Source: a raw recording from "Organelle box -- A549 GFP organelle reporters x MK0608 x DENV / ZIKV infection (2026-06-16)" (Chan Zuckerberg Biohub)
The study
Live human lung adenocarcinoma A549 cells, each well with one GFP organelle marker and one mCherry virus reporter, are filmed with or without dengue or Zika virus, in the antiviral MK-0608 (a chemical inhibitor of viral genome replication) or its solvent DMSO.

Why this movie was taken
It is one of 16 fields of the dengue plus MK-0608 (30 uM) well; other wells with this marker are uninfected with DMSO, uninfected with MK-0608, and dengue with DMSO. Fields may overlap and are not independent replicates. Top left: GFP-SEC61B (endoplasmic reticulum). Top right: label-free phase, one plane. Bottom left: mCherry pAL40, a dengue infection sensor; from general knowledge, not the record, such sensors are anchored in the endoplasmic reticulum and enter the nucleus once cut by the viral protease. Bottom right: merge, GFP green, mCherry magenta. Four frames at 0, 6, 12 and 18 h after the first; filming began a few hours after virus was added, dose not given. 0.353 µm per pixel. GFP is a maximum projection that may miss part of the cell depth; gamma is 0.7, bright parts can saturate, and bleaching, drift and focus are uncorrected. Cells can move, divide or detach unseen between frames.

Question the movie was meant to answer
In dengue-exposed cells given MK-0608, where is the sensor signal, and do it, the endoplasmic reticulum marker or the cells change over 18 h?

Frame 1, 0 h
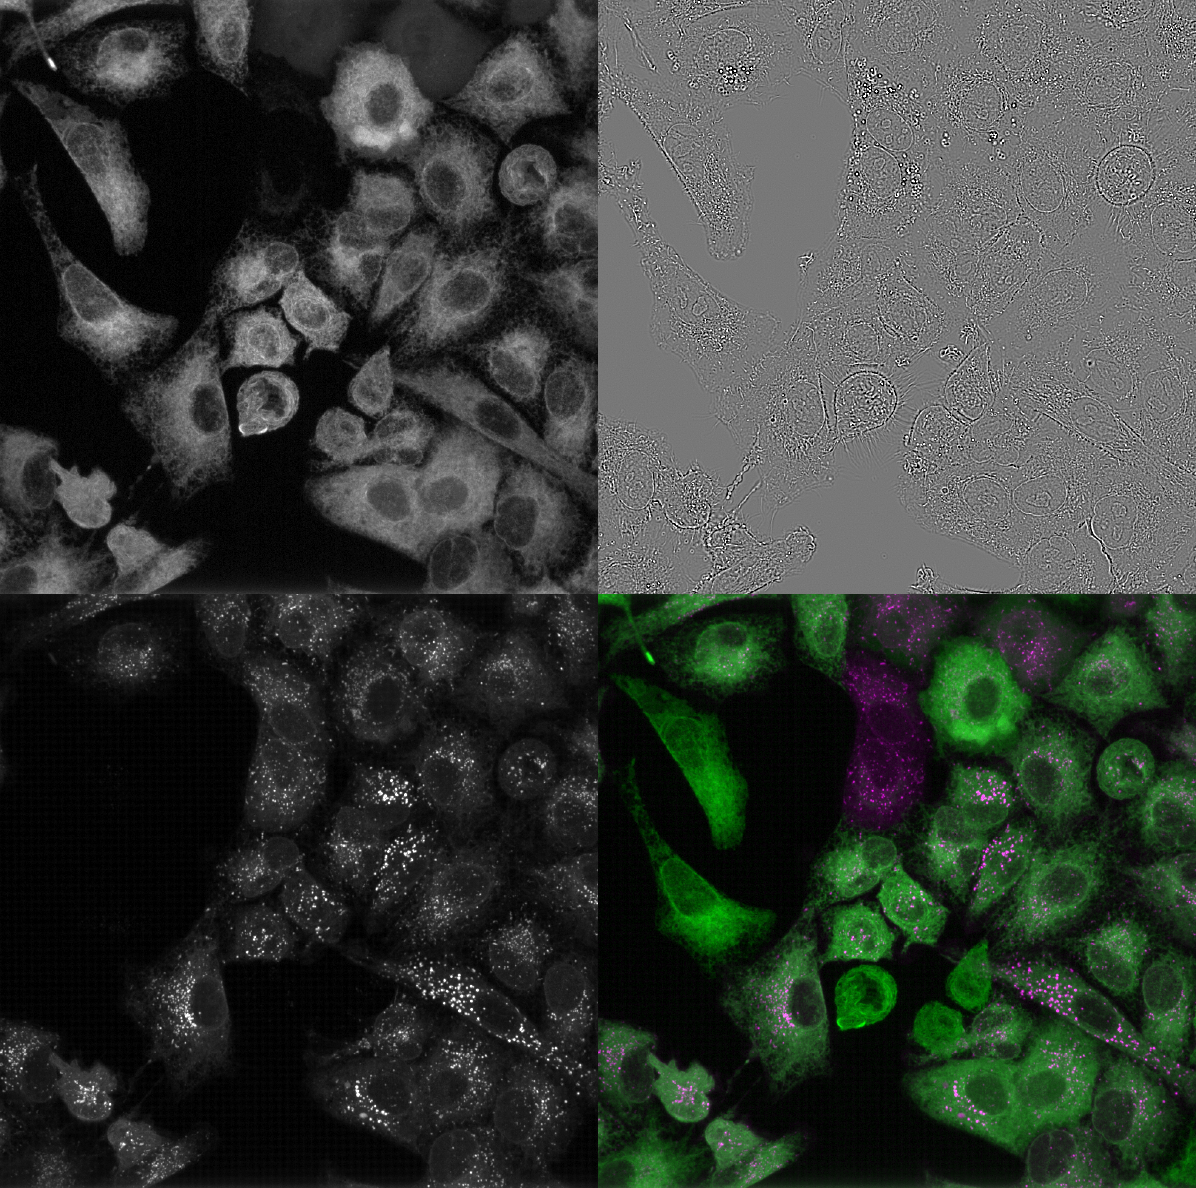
These A549 lung epithelial cells carry SEC61B-GFP, a subunit of the ER's protein-translocation channel, which marks the nuclear envelope, dense perinuclear ER and the peripheral tubule network. Dengue translates its polyprotein at ER membranes, and its protease (NS2B-NS3) cuts it there, before replication remodels those membranes. A sensor probably anchored in the same ER should release mCherry into the nucleus when cut. MK-0608, known as a nucleoside analogue that blocks the viral polymerase, should stop genome amplification, although incoming genomes could still be translated into a little protease. The experiment asks whether the sensor then stays out of the nucleus.

A few hours after virus addition, the ER looks largely intact: spread cells have fine peripheral tubules and clear envelopes around dark nuclei. Most sensor-positive cells hold mCherry outside the nucleus, as dim cytoplasmic and nuclear-rim signal plus bright puncta. The puncta are probably sensor in lysosomes or aggregates, since SEC61B does not concentrate with them. So protease activity is not evident, but this early it need not be even without drug. Reporter levels vary: the two elongated cells at the gap's edge show almost no sensor and cannot report infection, while a neighbour across the gap has sensor but little SEC61B. A few cells are rounded, one with retraction fibres, suggesting division or detachment.

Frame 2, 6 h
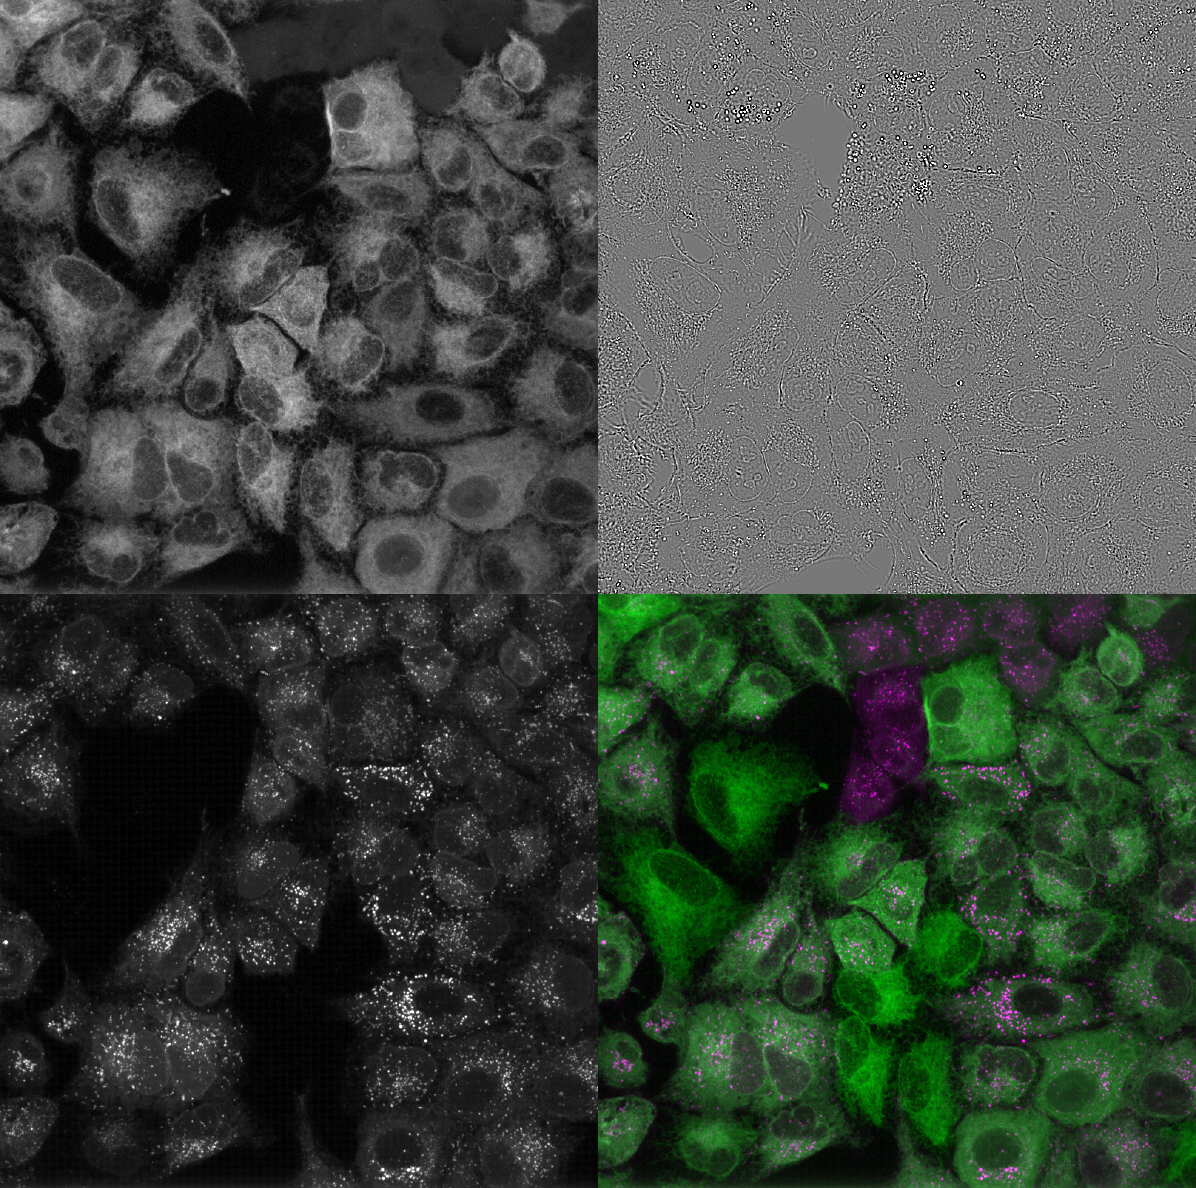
The monolayer is growing and spreading while the sensor stays outside the nucleus, so there is still no sign of widespread dengue protease activity. Sensor-positive cells keep their mCherry in perinuclear puncta plus faint reticular and nuclear-rim signal. Some nuclei carry a weak haze, but none clearly outshines its cytoplasm, and uninfected cells carry the same haze and puncta. This field alone therefore cannot tell suppressed from absent infection. In one field of the drug-free dengue well, though, about four nuclei have already filled smoothly by now, so the empty nuclei here fit MK-0608 holding back genome amplification, and with it the supply of protease.

The cells look healthy: the two sensor-poor cells have flattened into the gap, and others have filled the open space below. Where a rounded SEC61B-rich cell stood among sensor-poor neighbours, four spread sensor-poor cells now sit. That makes mitosis its likelier fate than detachment, though division was not captured. SEC61B still outlines envelopes and fine peripheral tubules. Several nuclei are indented or lobed beside dense ER, but uninfected A549 cells, with or without the drug, show such nuclei too, so this shape is not a sign of infection.

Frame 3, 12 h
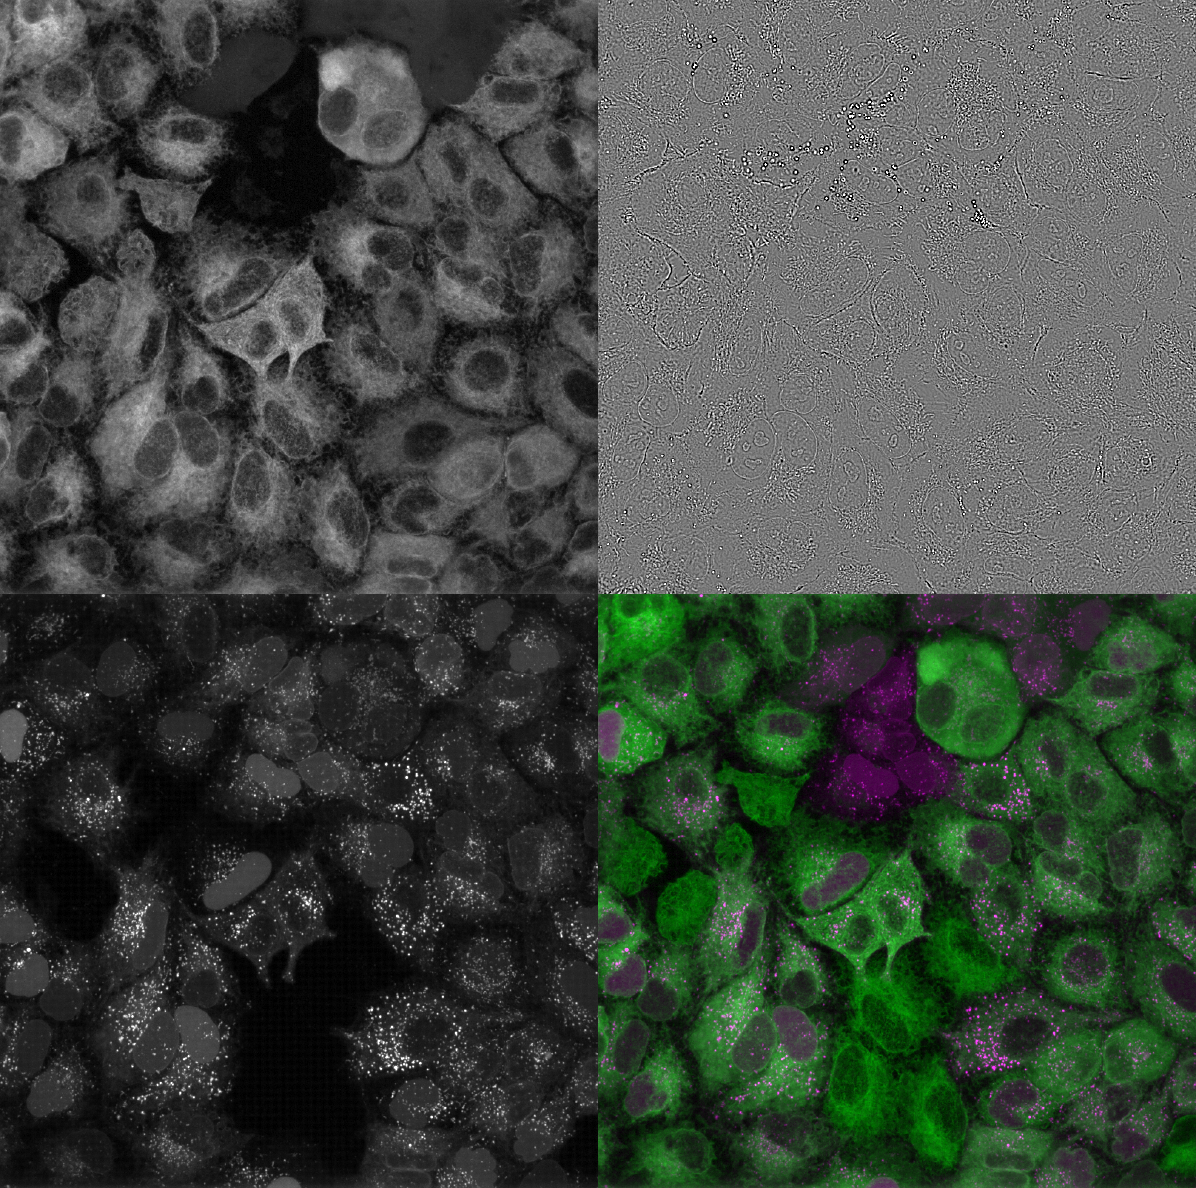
The dengue sensor has now entered the nucleus in a first group of cells. Smooth mCherry clearly fills about nine nuclei that were dark or only hazy at 6 h, and fills others faintly, including nuclei of SEC61B-poor cells, as expected if viral protease has freed the reporter from the ER. Nonspecific or drug-driven release is unlikely, because uninfected cells in the same drug keep almost all nuclei unfilled at this time. MK-0608 has therefore not abolished protease activity, but it seems to be slowing it: a drug-free dengue field already has about 25 filled nuclei, and brighter ones. The polymerase block may be incomplete, or translation of incoming genomes may make enough protease for a sensitive sensor; cleavage does not measure genome amplification.

The response is uneven. Some puncta-rich cells keep dark nuclei, and the puncta persist, probably as a pool the protease cannot reach. Of two touching nuclei, only one is strongly filled, suggesting separate cells rather than one binucleate cell.

The ER keeps clear envelopes and fine tubules, without the bright juxtanuclear masses seen in the drug-free dengue field. A SEC61B-bright cell with two nuclei has a smoother, rounder outline, but its footprint has grown rather than shrunk, so it is not rounding up to detach; its nuclei show little mCherry.

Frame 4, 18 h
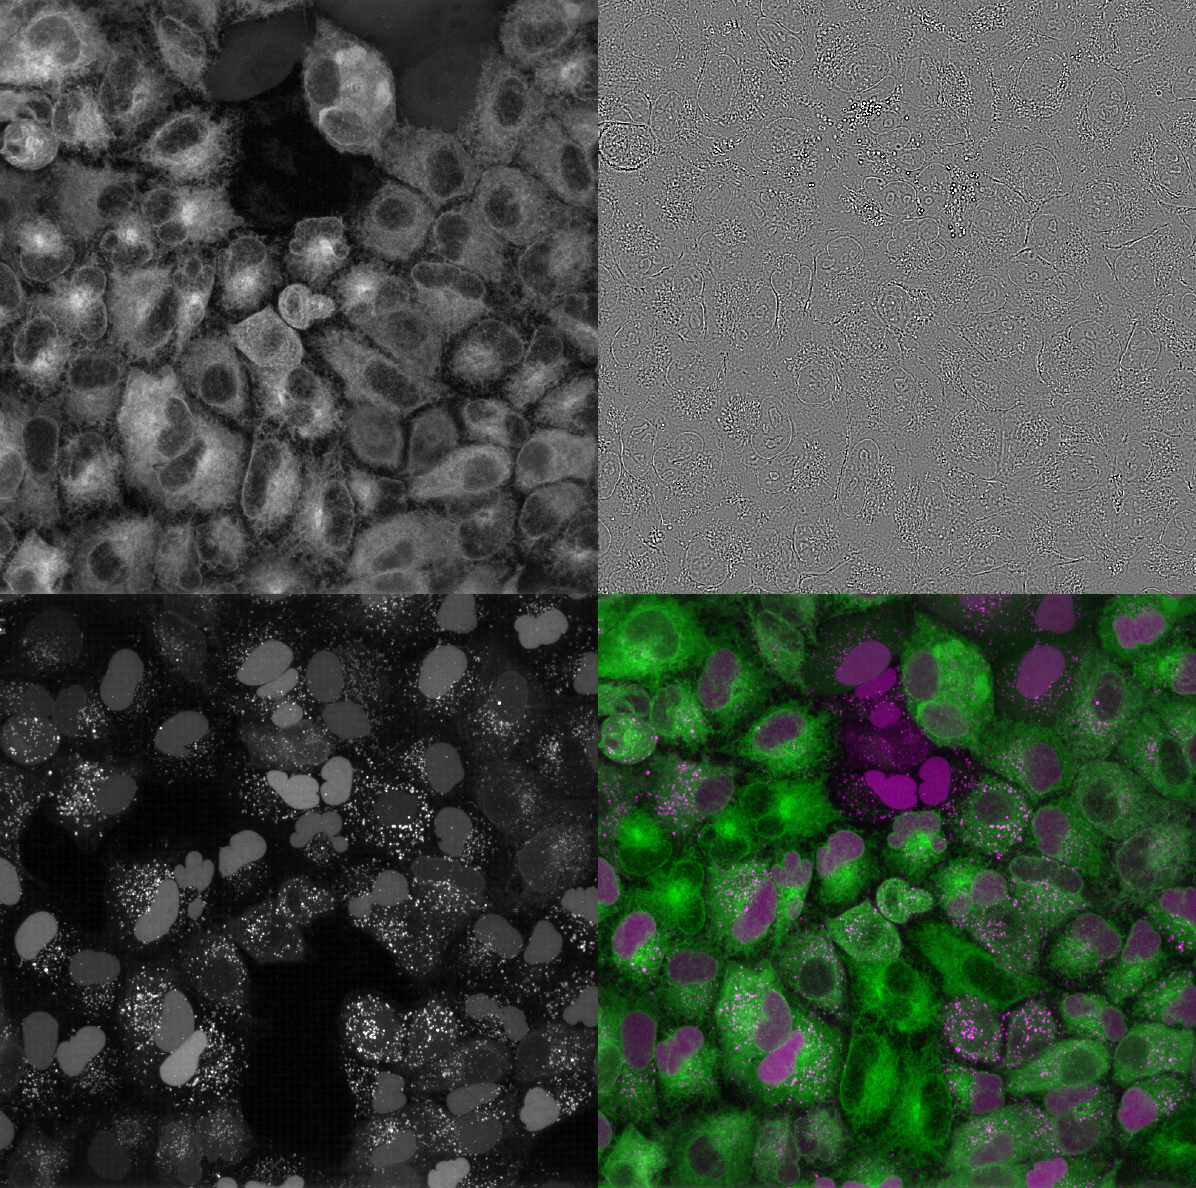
Sensor cleavage is spreading and deepening despite MK-0608. Clearly filled nuclei rise from about nine to 34, often well above their cytoplasm, and now make up most sensor-positive nuclei, including most of the SEC61B-poor cluster at the gap. Of the touching nuclei, both are now filled but unequally. Uninfected cells in the drug still keep nearly every nucleus unfilled, so viral protease is the likely cause. The drug-free dengue field reached a similar state at 12 h, so the drug seems to have delayed infection by roughly 6 h rather than stopped it.

The ER has now changed too. In many cells SEC61B gathers into a bright, compact focus beside the nucleus, while fine tubules persist further out. Sensor-poor cells show this as well, so the sensor is not needed to produce it. Dengue is known to concentrate ER into perinuclear replication compartments [PMC10754076]. The drug-free dengue field has brighter masses of this kind, whereas uninfected fields show looser juxtanuclear ER that does not brighten over the same interval, even as cells crowd. This favours infection over drug or crowding, and makes an incomplete polymerase block more plausible than leftover genome translation alone. The lobing of the nuclei around the ER is less telling, since uninfected cells have it.

Some cells hold out: a puncta-rich cell appears replaced by two small neighbours with unfilled nuclei, probably daughters. The SEC61B-bright two-nucleus cell has drawn in to a smaller, more pointed outline, and both nuclei now carry equal mCherry, as expected when they share one cytoplasm.

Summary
SEC61B-GFP marks the ER, where dengue makes its polyprotein and protease. The sensor, probably anchored there, should send mCherry into the nucleus when cut. MK-0608 should block genome copying, not translation of incoming genomes.

At 0 and 6 h, the cells kept mCherry in cytoplasmic puncta and faint ER-like signal, with nuclei dark or slightly hazy, while the monolayer spread into its gaps. By 12 h about nine nuclei had clearly filled, and by 18 h about 34, most of the sensor-positive nuclei. The ER kept envelopes and peripheral tubules throughout, but by 18 h many cells had gathered SEC61B into a bright compact focus beside the nucleus.

Most cells stayed spread, without widespread death. The likeliest reading is delayed, uneven protease activity despite the drug. A drug-free dengue field had about 4 filled nuclei at 6 h and 25 at 12 h, so the empty nuclei at 6 h here fit real but temporary suppression.

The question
The movie answers where the signal goes clearly: it is outside the nucleus at 0 and 6 h, in a first group of nuclei at 12 h and in most sensor-positive nuclei at 18 h, while puncta persist. The ER changes visibly at 18 h, and the cells become more crowded but mostly stay attached.

With the control wells it also answers much of what MK-0608 does. Two uninfected fields in the drug and one in DMSO kept nearly all nuclei unfilled for 18 h, so release is not caused by the drug or by time in culture. A second field of this well matched this one (0, 0, 8 and 30 filled nuclei). Compared with the drug-free dengue field, filling lags by about 6 h and is dimmer, so the drug delays protease activity without preventing it. The sensor still does not measure genome replication, and a few fields from single wells cannot give an infection rate or a precise delay.

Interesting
First, the juxtanuclear ER foci at 18 h also occur in sensor-poor cells, so they could reveal infection without a sensor. Brighter foci by 12 h in drug-free dengue, and no such brightening between 12 and 18 h in uninfected wells, make replication compartments likelier than drug or density. Lobed nuclei occur in uninfected wells too and are not a useful sign. Staining for double-stranded RNA, NS3 and a centrosome marker would show whether each focus is a replication site or ER crowded around the centrosome.

Second, some puncta-rich cells keep unfilled nuclei at 18 h beside filled neighbours. They may be uninfected, controlling the virus, or storing sensor where protease cannot cut it; I cannot choose. The puncta themselves are not viral, since uninfected cells have them. NS3 staining with LAMP1, a lysosome marker, would test this.

Third, cells in the SEC61B-poor cluster carry many refractile granules in phase from 0 h, before its nuclei fill. These could be lipid droplets, which dengue can use, or lamellar bodies, as A549 cells resemble type II alveolar cells. Some uninfected cells have similar granules, so they probably reflect cell state rather than infection. A neutral-lipid dye plus ABCA3, a lamellar-body marker, would identify them.

